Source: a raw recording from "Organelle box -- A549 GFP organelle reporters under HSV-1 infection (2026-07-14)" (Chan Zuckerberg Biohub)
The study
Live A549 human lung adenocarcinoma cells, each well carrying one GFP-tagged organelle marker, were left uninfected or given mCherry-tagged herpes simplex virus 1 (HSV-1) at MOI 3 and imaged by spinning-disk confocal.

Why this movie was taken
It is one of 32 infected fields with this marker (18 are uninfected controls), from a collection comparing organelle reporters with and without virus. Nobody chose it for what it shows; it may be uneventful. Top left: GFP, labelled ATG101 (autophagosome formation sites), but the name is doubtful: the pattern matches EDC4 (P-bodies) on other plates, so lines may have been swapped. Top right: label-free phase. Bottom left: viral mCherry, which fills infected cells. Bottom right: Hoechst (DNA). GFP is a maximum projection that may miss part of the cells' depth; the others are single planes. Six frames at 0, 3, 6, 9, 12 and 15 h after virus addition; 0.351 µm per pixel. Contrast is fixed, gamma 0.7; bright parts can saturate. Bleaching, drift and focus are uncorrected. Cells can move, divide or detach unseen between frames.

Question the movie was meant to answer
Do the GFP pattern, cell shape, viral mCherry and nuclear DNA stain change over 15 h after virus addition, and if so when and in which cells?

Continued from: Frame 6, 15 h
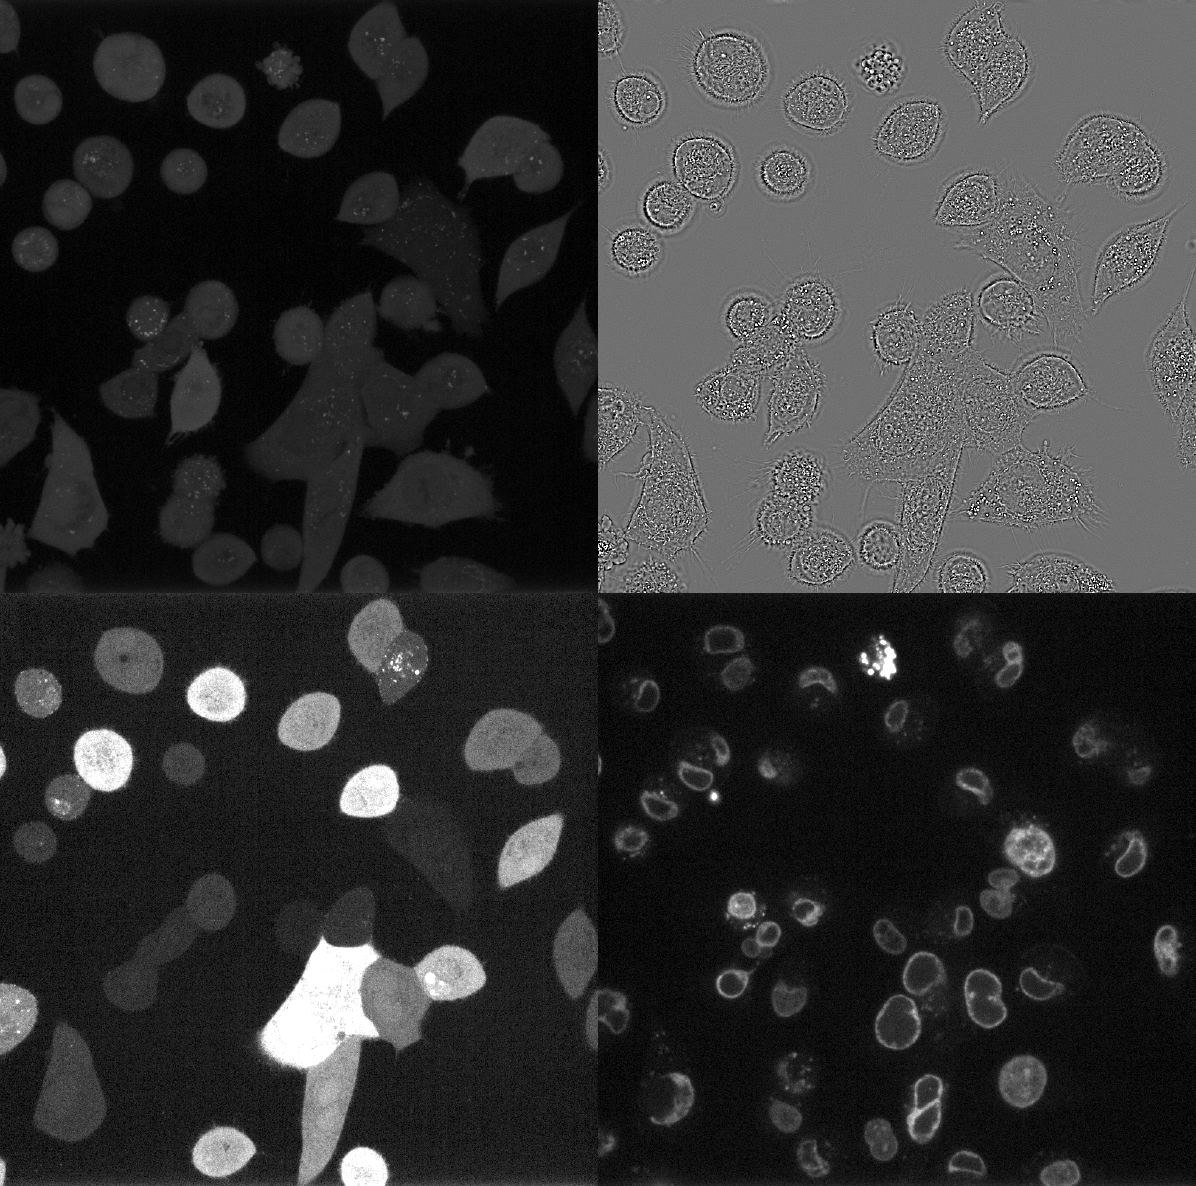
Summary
HSV-1 takes over A549 cells by delivering its genome to the nucleus and switching on a cascade of viral genes; in other work, replication compartments then displace host chromatin (PMC6832731). Here no cell shows mCherry at 0 or 3 h. Reporter expression first appears by 6 h, clearly in one rounded cell and faintly in a few others, including a large spread cell and its attached neighbour. It covers about a third of the cell area at 9 h and four fifths at 15 h, although levels and onset differ greatly between neighbours.

Many cells retract and round between 3 and 9 h, often before detectable mCherry, and cell cover falls from 61% to 34% over 15 h. Three uninfected fields instead spread to 87–90%, and two other infected fields shrink like this one. Even so, the brightest spread cell stays flat and several infected cells taper again later. A few positive nuclei are rim-like at 6 h, many by 9 h and more by 12–15 h. At 12 h mCherry is enriched within the rimmed nuclei of the brightest spread cell, consistent with viral remodelling. Puncta of the GFP-tagged protein become less conspicuous early in many cells but persist in many infected ones. Two pairs of neighbours probably fuse, one cell probably divides, and a few bleb and fragment, probably dying.

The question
The movie answers mostly, with help from uninfected fields. Viral mCherry changes clearly: absent at 0–3 h, detectable by 6 h, widespread by 9–12 h and strongest at 15 h. Nuclear DNA also changes clearly: hollow, rimmed nuclei rise from about 4 of 34 measured at 6 h to 16 of 28 at 15 h, against at most two per frame in uninfected fields. The late-onset spread cell, filled at 12 h and patchy at 15 h, links the change to infection most directly. Focus limits subtler readings.

Cell shape changes strongly between 3 and 9 h. Retraction separates infected from uninfected wells, so it is very probably caused by infection or the inoculum, but it tracks mCherry loosely from cell to cell. The GFP puncta show no consistent infection-linked change: the early loss occurs in uninfected fields too, and puncta then persist in many positive cells. Diffuse GFP does differ, falling about 40% here while uninfected fields change by about a tenth, but it also falls in mCherry-negative cells. The doubtful marker identity leaves the meaning unresolved.

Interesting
1. Rounding often precedes the reporter, yet uninfected cells keep spreading and the brightest spread cell never rounds. Incoming virions or early proteins may disrupt adhesion; host shutoff reduces integrin and matrix genes by 8 h in fibroblasts (PMC7925104). The link to infected wells is clear; its cause is not. UV-inactivated virus, a vhs-null virus and staining for ICP4 and focal adhesions at 3–6 h would separate these.

2. Chromatin rims occur in some cells with barely detectable mCherry at 6–9 h, and two nuclei in one bright cell differ at 9 h, one rimmed and one filled. Reporter level may thus be a poor measure of nuclear progression, which may instead follow when each nucleus received genomes. Confidence is moderate, because rounding and single-plane focus also alter nuclear appearance. Hoechst z-stacks with ICP8 staining or EdC-labelled viral DNA, with and without a viral polymerase inhibitor, would test whether replication drives the rims.

3. Two neighbouring cells at 12 h appear as one larger round cell with two nuclei and evenly shared mCherry at 15 h, and the brightest spread cell appears to arise the same way between 3 and 6 h. Both suggest glycoprotein-driven fusion; the earlier might involve incoming virions. Confidence is moderate. Frequent imaging, membrane labels, mixing of differently labelled cells and a gB-deficient virus would distinguish fusion from overlap.

